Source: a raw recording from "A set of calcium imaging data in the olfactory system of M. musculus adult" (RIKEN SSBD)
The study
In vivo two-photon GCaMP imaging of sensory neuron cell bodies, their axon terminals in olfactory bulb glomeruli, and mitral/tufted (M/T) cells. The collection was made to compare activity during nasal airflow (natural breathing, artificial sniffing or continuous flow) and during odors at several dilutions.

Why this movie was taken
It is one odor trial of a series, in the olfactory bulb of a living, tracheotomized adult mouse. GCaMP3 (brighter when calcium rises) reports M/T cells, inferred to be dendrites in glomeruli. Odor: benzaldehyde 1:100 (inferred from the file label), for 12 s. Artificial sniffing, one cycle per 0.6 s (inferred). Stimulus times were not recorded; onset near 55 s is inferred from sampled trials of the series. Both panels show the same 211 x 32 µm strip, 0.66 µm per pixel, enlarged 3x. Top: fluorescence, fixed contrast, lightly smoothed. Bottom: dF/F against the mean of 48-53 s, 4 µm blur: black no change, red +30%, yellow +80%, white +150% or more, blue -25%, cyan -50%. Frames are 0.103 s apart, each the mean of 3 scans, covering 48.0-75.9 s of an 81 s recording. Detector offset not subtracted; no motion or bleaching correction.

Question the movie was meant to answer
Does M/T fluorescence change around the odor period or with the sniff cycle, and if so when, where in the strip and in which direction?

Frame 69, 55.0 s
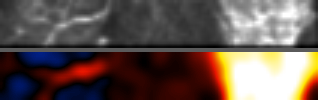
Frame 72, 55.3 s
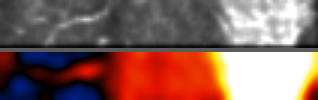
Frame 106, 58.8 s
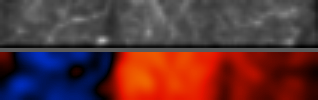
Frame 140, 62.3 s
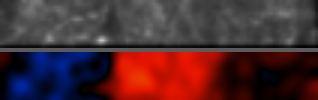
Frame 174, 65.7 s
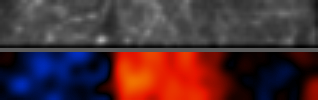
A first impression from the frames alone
The middle rhythm during odor may be rhythmic suppression cut into a tonic excitation, not rhythmic excitation. Seen: after the early peaks near +80%, sniff peaks under odor (about +46-55%) approach the flat level after odor (+56-70%), while troughs drop to about +29-34%. When odor ends the troughs vanish and the peaks hardly change. The rhythm also peaks about 0.17 s after the first territory's. Inference: odor could set up a slow tonic drive early, and each inhalation could bring a pulse of inhibition or receptor antagonism that pulls calcium down. Stopping inhaled odor would then reveal the tonic level, explaining the off-rise and the loss of rhythm with one process. The notes assume the opposite sign, with each inhalation exciting.

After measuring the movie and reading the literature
First odor-free sniff: the usual dip is missing
In one odor-excited patch of one mouse's olfactory bulb, calcium rises and falls with every sniff of benzaldehyde, and in 4 of 4 trials the fall is missing at the first sniff expected to be odor-free, which suggests but does not prove that odor was helping to pull the signal down.

What cannot be tested comes first: no movie skips a sniff, blocks receptors or records pump and valve, so the sign of each sniff's effect stays inferred. All data are 4 trials of one field and one odor.

The middle territory, probably dendritic tufts of one glomerulus, oscillates once per sniff during odor and settles to a raised, nearly flat plateau afterwards. Sniffing goes on, because the left territory keeps oscillating at 1.66-1.67 Hz. The first reader's numbers are too neat: late peaks lie 0.50-0.92 of the way from trough to plateau, early peaks exceed it, and peaks vary between trials while the settled plateau does not. The 0.17 s lag fits either sign.

A sharper test uses the right territory's abrupt onset as an odor-arrival phase. Middle calcium falls after that phase in 72 of 72 in-odor cycles. At cycle 20, 12.0 s later and the first arrival expected to be odor-free, it rises by 21-36 points instead, in 4 of 4 trials. The sign survives clock shifts of 0.1 s either way and holds in every sub-region. The rise just before is ordinary in three trials and low in one; the next rise is missing in all four. Removing odor therefore seems to remove the fall first.

Pulsed excitation that merely decays is excluded in 4 of 4: it predicts 45-70 where 100-129 is seen. Holding drive at its in-cycle maximum comes closer, without a post-odor fit. The left territory, suppressed by odor, departs from trend in the same cycle, fitting a shared release.

Several results go against a pure version. Odor first excites this territory from baseline. Off-rises start slightly slower than ordinary rises in 3 of 4, then exceed the model in 4 of 4 at 0.3 s and fall short of it later in two. Falls are no faster than the indicator's decay elsewhere. In movie 18 the fall before offset is already shallow. A separate excitatory off-response, or an offset one cycle earlier than assumed, remains possible.

Motion and spill-over do not explain it, and three-scan averaging cannot reverse a fall.

I favour a mixture: a drive outlasting odor, phasic excitation, and phasic odor-linked suppression (0.5 that suppression matters, 0.15 that it is everything). Inhalation-linked suppression is known (PMC6597857); what is left is its apparent disappearance at offset from an odor-raised level. The source paper could not be read.

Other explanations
1. Pulsed excitation during odor plus a separate excitatory off-response (network, receptor or centrifugal): about 0.35. For: (a), (b) and (d) in the explanation; the left territory also rises above its pre-odor baseline. Against: in 4/4 trials it must start within about 0.1 s of the expected fall and replace it. Not excluded: if odor ended one cycle earlier than assumed, the k = 19 fall would be passive decay and the off-response would begin at the trough. The left territory's departure only in k = 20 argues against this but follows M by about 0.15-0.3 s, so it could lag.
2. Pulsed excitation with passive decay and no off process: below 0.03. Predicts 45-70 at +0.3 s; observed 100-129 in 4/4.
3. Residual odor turning tonic in nose or mucosa, or relief from receptor saturation as concentration falls: about 0.1. For: plateau lasts to the end of the clip. Against: switch within one cycle in 4/4; right territory silent until about 74.5-76 s, though it may be adapted.
4. Motion, spill-over, display: below 0.02.
The 0.17 s lag fits either sign.

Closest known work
NEAREST OPENED: PMC6597857 (passages read). Artificial inhalation, GCaMP6f in M/T cells. Same: phasic suppression linked to inhalation exists (9% of mitral, 2% of superficial tufted responses at 0.25 Hz; reported as more prevalent at 2 Hz elsewhere), and long excitation can outlast a sniff. Differs: suppression is measured below the pre-inhalation baseline, not inside an odor-raised level; the passages read do not describe the fall vanishing at odor offset. That offset timing is what is left as new.
PMC8059884 (passages read): glutamate input to M/T dendrites can be tonic, respiration-coupled or suppressed, and M/T suppression usually accompanies reduced glutamate. Same ingredients, no such offset switch in the passages read; it also favours withdrawn excitation over inhibition.
PMC8578712 (passages read): blockers replace inhalation transients with weak tonic signals; suppressive calcium responses survive GABA-B block but not APV+NBQX.
PMC5179112 (passages read): respiration-driven inhibition gates M/T responses; electrophysiology, optogenetics, models.
PMC7335155 (opened for keywords, only its reference list returned; abstract): receptor antagonism, plausibility only.

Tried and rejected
Deconvolution of peak against plateau drive: undecided; peak drive is below the plateau for short tau, at or above it for 0.3-0.5 s. Waveform asymmetry: near-symmetric at this sampling, uninformative. Fast falls as a sign of active inhibition: not shown. Rhythm and plateau maps: correlated, as expected under either sign. Registration failed once, repeated in a check. Two searches refused at the limit. Averaging check: each frame is the mean of 3 scans and the trace averages a wide region; this rounds peaks and limits timing to about 0.1 s, but cannot turn a fall into a rise in 4/4 trials and 12/12 sub-regions. Region averaging may mix excited and suppressed dendrites. The clip starts at 48 s and ends at 75.9 s, so the plateau's end is not seen.

